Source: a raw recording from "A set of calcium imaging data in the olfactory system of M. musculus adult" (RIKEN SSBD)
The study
The authors use two-photon GCaMP imaging in living adult mice to record sensory neurons, their axon terminals in olfactory bulb glomeruli, and mitral/tufted cells, and compare activity during nasal airflow and during odors at several dilutions.

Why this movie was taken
It is one of a series pairing benzaldehyde or valeraldehyde (1:100) with periodic or continuous airflow; at least one other recording has the same caption. This one is labelled benzaldehyde, periodic airflow (one artificial sniff per 0.6 s); these conditions are inferred from file labels and, for the airflow, the series' signals. The tissue is olfactory bulb, probably mitral/tufted dendrites in glomeruli (inferred); GCaMP variant not recorded. Both panels show the same 509 x 24 µm strip (0.66 µm per pixel, enlarged 3x). Top: fluorescence in gray. Bottom: change from the 47-52 s mean, blurred by 4 µm: black none, red +30%, yellow +80%, white +150% or more, blue -25%, cyan -50%. The excerpt covers 47.0-68.8 s of 76 s; frames are 0.106 s apart, each the mean of 3 scans. Odor times are not recorded; onset near 54 s is inferred from other trials. Motion and bleaching are uncorrected, and the strip may be uneventful.

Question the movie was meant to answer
Does calcium in this strip change during the odor period or with the airflow pulses, and if so where, when and in which direction?

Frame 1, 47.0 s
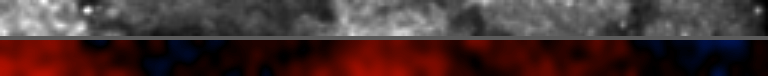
Olfactory bulb glomeruli are probably what we see here: patches of GCaMP-filled neuropil about 75 µm or more across, separated by darker gaps where juxtaglomerular cell bodies and vessels usually lie. In the mouse, axons of sensory neurons sharing one odorant receptor converge on a glomerulus and release glutamate onto the apical tufts of its mitral and tufted cells. Calcium enters these dendrites through glutamate receptors and voltage-gated channels, while periglomerular and short-axon cells inhibit both terminals and tufts. Many sensory neurons also respond to airflow pressure, so each artificial sniff can drive some glomeruli without odor; about half of glomeruli show such airflow responses in earlier work [reviewed in PMC13116878]. Benzaldehyde may add excitation, suppress the airflow rhythm, or change nothing, glomerulus by glomerulus.

The odor is probably still several seconds away, yet calcium is not uniform relative to its own baseline. The bright glomerulus at one end of the strip and the bright one near the middle sit roughly 15% above their 47–52 s means, the neuropil beside the middle one is weakly raised, and the far end is near its mean. Elevation that follows individual glomeruli suggests they were caught near the peak of an airflow-driven response. Spontaneous activity or tissue motion could look similar in one frame; recurrence every 0.6 s would favor airflow.

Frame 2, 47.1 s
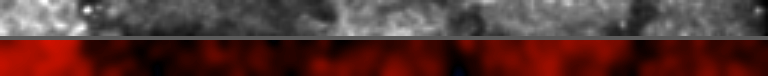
Calcium appears to be shifting between glomeruli within a tenth of a second, still well before the expected odor. The neuropil just beyond the middle glomerulus climbs from weakly raised to roughly 15% above its mean, and the far end goes from near its mean to almost 10% above. Meanwhile the middle glomerulus slips back a little, and the bright glomerulus at the opposite end edges higher, to just over 20%. The earlier suggestion that both bright glomeruli were near a peak now fits the middle one better than the end one.

If one air pulse drives all of these, their tufts are probably at different phases of the response. In other olfactory bulb recordings under artificial inhalation, mitral and tufted cells differ in onset latency and time to peak [PMC6597857], reflecting at least partly the timing of their input. The changes are modest and span a single frame step, so tissue movement or spontaneous activity could also explain them; the same order would have to return about 0.6 s later.

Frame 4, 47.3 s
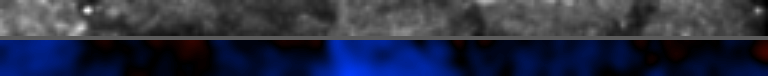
Calcium is now falling across nearly the whole strip, as expected if the tufts are clearing calcium after one airflow pulse. The glomeruli do not fall together. The middle one leads, dipping just below its mean at 47.2 s and reaching roughly 15% below by 47.3 s. The bright end glomerulus drops from just over 20% above to about 10% below, while the neuropil beyond the middle one and the far end stay raised at 47.2 s, then fall to slightly below or near their means. This supports the earlier idea of different response phases.

Receptor-neuron input probably wanes between pulses while pumps and buffers remove dendritic calcium; periglomerular inhibition may hasten the fall. Values below the mean need not signify suppression, because the baseline averages peaks and troughs. Small bright landmarks stay put, arguing against sideways movement, although a focus shift remains possible. A return near 47.6–47.7 s would favor airflow.

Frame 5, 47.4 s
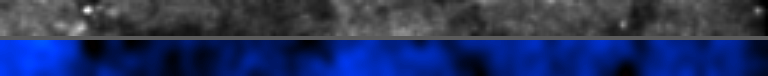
The glomeruli now reach a shared low point between air pulses. The middle glomerulus has nearly stopped falling, slipping only from about 14% to 16% below its mean, while the bright end glomerulus still drops from about 11% to 23% below. The neuropil between them falls to nearly 10% below, and the neuropil beyond the middle one and much of the far end to around 13% below. The middle glomerulus therefore led the decline, but both bright glomeruli are lowest in this same frame, so any phase lead is shorter than the 0.1 s between frames.

Receptor-neuron drive has probably lapsed, leaving pumps and exchangers to clear calcium from the tufts. The end glomerulus fell from about 22% above to 23% below its mean within three frames, quick for GCaMP but plausible for a fast variant. A focus shift could lower the whole strip, though it would not readily explain the staggered decline. If airflow sets this rhythm, the middle glomerulus should rise first.

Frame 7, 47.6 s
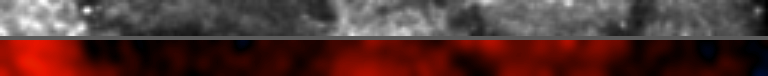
Calcium is rising again across most glomeruli, about 0.6 s after the first elevation, which is what a new air pulse should produce. As predicted, the middle glomerulus recovers first, going from about 16% below its mean to roughly 6% above at 47.5 s, when the bright end glomerulus has only regained its mean and the far end is still below. By 47.6 s the middle one is slowing near 14% above, while the end one climbs to about 26% above. The neuropil beyond the middle reaches about 13% above, and the far end barely passes its mean. Both bright glomeruli began rising within the same frame step, so the lead is probably under 0.1 s.

Pressure-sensitive receptor neurons are probably releasing glutamate onto the tufts again, with amplitude and timing set by each glomerulus's input and local inhibition. The bright spot beside the end glomerulus hardly changes, which argues against a focus shift. One repeat cannot exclude the animal's own breathing, but the rhythm precedes the expected odor.

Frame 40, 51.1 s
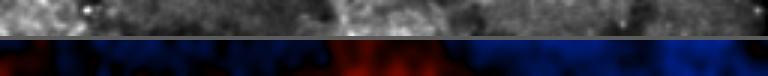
The glomeruli are still following a steady rhythm of 0.60 s, in much the same order and with no lasting shift in calcium, so this looks like the airflow-driven state before odor. In the latest cycle the middle glomerulus leads, rising about 14% above its mean at 50.6 s. The bright end glomerulus is highest around 50.7 s. The neuropil beyond the middle and the far end rise later and stay raised at 50.8 s, when the middle has already slipped to or below its mean. Troughs follow at 50.9–51.0 s, and by 51.1 s the middle is rising again while the far end remains low.

Across these cycles the middle glomerulus runs only about 0.03–0.04 s ahead of the end one, with the far end about 0.06–0.07 s behind it. Such stable phase differences are probably set by receptor-neuron latency and local inhibition. The far end reaches roughly 12% above its mean, so its weak response at 47.6 s mainly reflected lateness. Whole-tissue movement fits poorly with this order and the steady bright landmarks. Breathing is an unlikely source too, because the same strip recorded under continuous airflow lacks the 0.6 s rhythm before odor.

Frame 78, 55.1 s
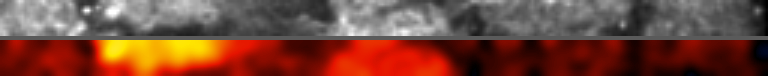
Benzaldehyde has probably now reached the nose, because the glomeruli abandon an airflow pattern that had held unchanged until about 54.5 s. Calcium first sits slightly lower and longer than in earlier troughs, about 29% below the mean in the bright end glomerulus and 24% in the middle one at 54.6–54.7 s. The next peak of the end glomerulus comes about 0.8 s after the last instead of 0.6 s, so a delayed air pulse at odor switching probably explains the deeper trough. Calcium then surges. The neuropil beside the end glomerulus, until now only weakly modulated, by about 5%, averages about 70% above its mean, with parts near 80%, at 55.0 and 55.1 s. Its sharp outline, about 80 µm long, marks it as a separate glomerulus, probably innervated by benzaldehyde-sensitive receptor neurons.

The order has also changed: this glomerulus and the far end, which reaches about 30%, rise first by 54.9 s, whereas the middle one, formerly the leader, is still below its mean and reaches about 30% above only at 55.1 s, when the far end is already falling. The end glomerulus also peaks about 30% above. Slower odor-driven input or lateral inhibition might delay the middle one. The steady bright spot nearby argues against movement. Persistence over further pulses would support odor.

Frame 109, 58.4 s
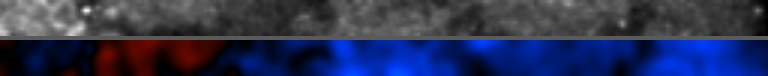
Benzaldehyde first excited the whole strip, then put it into a lasting state of selective excitation against broader suppression. The second odor pulse was the broadest: at 55.5–55.7 s the far end reached about 45% above its mean, the end glomerulus 40%, the middle one about 33% and the neuropil beyond it 22%. Over the next two or three pulses these fell away, leaving the glomerulus beside the bright end one as the only strongly excited one. It still follows each pulse, cycling from about 10% to 50% above its mean without falling below it. The odor therefore seems to add a raised floor and a strong phasic response, though one weaker than the initial 70%, perhaps from receptor adaptation or growing inhibition.

Elsewhere calcium is now lower. The middle glomerulus barely regains its mean at its 58.1 s peak, and the far end and the neuropil beyond the middle stay below theirs all cycle. The end glomerulus keeps a large swing, from about 10% above to 25% below.

The changed order persists: the end glomerulus and far end peak around 57.9–58.0 s, the odor-excited and middle ones about 0.15–0.2 s later. This favors odor over a brief switching disturbance. Short-axon and periglomerular inhibition could explain the suppression, but so could reduced receptor input, since suppressed tuft calcium usually accompanies a fall in glutamate [PMC8059884]; bleaching might contribute, but not the reordering.

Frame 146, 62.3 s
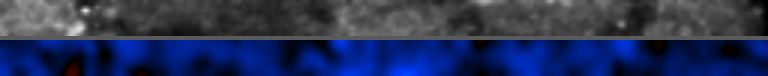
Benzaldehyde has probably left the nose, because the odor-driven pattern held until 60.5 s and then reversed. The odor-excited glomerulus gives one last pulse of about 47% near 60.5–60.6 s, then sinks with no further clear pulse, passing below its mean by 61.2 s and reaching 12–19% below by 61.7–62.3 s. Receptor adaptation, lingering feedback inhibition or an afterhyperpolarization in its tufts could each hold it there; bleaching could add to it.

The neighboring end glomerulus rebounds at the same switch: its pulse at 60.8–60.9 s reaches 57% above its mean, the neuropil beyond the middle 28% and the middle one 20%, so their suppression during odor was not mainly bleaching. At 62.0 s the end glomerulus still peaks about 50% above and falls only to about 11% below between pulses, so it has gained a raised floor and a somewhat larger swing. Opposite on- and off-responses of this kind occur in mouse mitral/tufted glomeruli [PMC13066794]. Release from inhibition is one possible cause. The bright spot beside it dims by about a tenth, so a slight tissue shift may distort local amplitudes.

The middle glomerulus again leads the end one slightly, but recovery is incomplete. The far end stays 15–24% below its mean during the 60.8 s rebound, and by 62.2 s only regains it, peaking almost 0.2 s after the end glomerulus, later than before odor.

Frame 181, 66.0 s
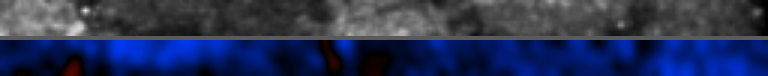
The strip has settled into an airflow rhythm that resembles the pre-odor state, except where benzaldehyde acted most strongly. The far end is recovering: it reaches about 7% above its mean at 65.7 s, after barely regaining it at 62.2 s, but it still peaks late, about 0.1 s after the end glomerulus. The middle glomerulus keeps its small lead. It fades by 65.7 s while the end glomerulus stays high, and by 66.0 s both are rising through about 5% below their means, the middle one from the deeper trough.

Two stronger after-effects persist. The odor-excited glomerulus stays about 13–20% below its mean through the whole pulse, so a brief afterhyperpolarization is less likely than slow receptor adaptation, lasting inhibition or reduced resting calcium; local bleaching could contribute. Its neighbor at the end still peaks about 40% above its mean, down from about 50% at 62.0 s, and its troughs remain shallow at 12–16% below. What I called a rebound is therefore an enhancement that lasts several seconds while slowly decaying. Weaker inhibition from the quieted glomerulus might link the two, but the movie shows only their coincidence.

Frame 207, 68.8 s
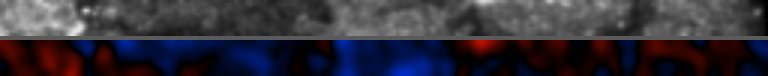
The glomeruli have nearly returned to their pre-odor airflow rhythm, and both after-effects of benzaldehyde are fading. The middle glomerulus leads again. After a shared trough at 68.4 s it is already above its mean at 68.5 s, peaks near 14% above at 68.6 s and is about 8% below by 68.8 s. The end glomerulus stays high through 68.7 s, the neuropil beyond the middle peaks then, and the far end is last, still slightly later than before odor. This restored order fits stable receptor-neuron latencies that the odor overrode only temporarily.

The odor-excited glomerulus has climbed from about 13–20% to 5–11% below its mean, with at most a faint pulse, while its neighbor's peak has shrunk from about 40% to 27% above, close to its pre-odor height. Such reversal favors slow adaptation or waning inhibition over bleaching. Their parallel recovery is compatible with an inhibitory link but does not prove one. The tissue has kept its position since 66.0 s, so a new shift does not explain the recovery.

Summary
Receptor-neuron axons probably drive mitral/tufted tufts in these glomeruli, while local interneurons shape the size and timing of their responses. From 47 to about 54.5 s, calcium rose and fell every 0.60 s, with the middle glomerulus about 0.03–0.04 s ahead of the end one and the far end about 0.06–0.07 s behind it, as expected from pressure-sensitive input. After a delayed pulse at 54.6–54.8 s, one weakly modulated glomerulus surged about 70% by 55.0 s, probably on benzaldehyde input. The rest of the strip was also excited for two or three pulses (at 55.5–55.7 s far end 45%, end 40%, middle 33%), then sank. From about 57 to 60.5 s the odor-excited glomerulus pulsed on a raised floor while the others were suppressed. At 60.8 s the end glomerulus abruptly peaked 57% above its mean, against about 20–25% before odor; by 61.7 s the odor-excited one lay nearly silent, 10–20% below baseline. Both after-effects had faded considerably by 68.8 s. The far end recovered last.

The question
Yes: calcium changes with both the airflow rhythm and the inferred odor period. The 0.6 s cycle runs through most glomeruli before odor, and is absent before odor from the same strip under continuous airflow, so airflow rather than breathing sets it. During probable odor, about 54.8–60.6 s, one glomerulus stays excited, while the middle, far, end and neighboring glomeruli shift downward after a brief excitation. After odor, the end glomerulus is enhanced, and the excited one and, more briefly, the far end are depressed. A second benzaldehyde trial repeats this sequence. The movie answers where, when and in which direction clearly; exact odor and pulse times remain unrecorded. The tissue shifted by about 1 µm during odor and the landmark beside the end glomerulus dims by about a tenth, so late amplitudes there may be off by that much.

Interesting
1. The end glomerulus goes from transient excitation to suppression, then to enhanced pulses that decay over about 8 s, mostly by a raised floor with a modestly larger swing. Mouse mitral/tufted glomeruli are known to show inverted, lasting responses after odor [PMC13066794]. Released inhibition is one explanation; restored or facilitated receptor input is another, since suppressed tuft calcium usually accompanies reduced glutamate [PMC8059884]. I am confident of the sequence, which repeats in the second trial, and not of the mechanism. Imaging glutamate and calcium together, then silencing short-axon or periglomerular cells, would separate these.

2. The odor-excited glomerulus follows airflow only weakly before odor (about 5%), pulses during it, then sits 10–20% below baseline. With valeraldehyde, the end glomerulus is strongly excited instead and is the one lowered afterward, so the depression seems to follow recent excitation more than place, bleaching or tissue shift. Rhythmic odor delivery may suffice for the pulses, because this glomerulus also pulses to benzaldehyde under continuous airflow. Confidence is moderate. Imaging receptor terminals and tufts would locate the adaptation.

3. Glomerular order is stable, rearranges during odor and largely returns: the middle glomerulus changes from a lead of about 0.03–0.04 s over the end one to a lag of about 0.15–0.2 s, in both benzaldehyde trials. Timing might therefore carry odor information. Confidence is fairly high for the reordering, lower for its use, because the pre-odor leads are shorter than one frame. Faster imaging with recorded airflow and varied odor concentration would measure latency properly.

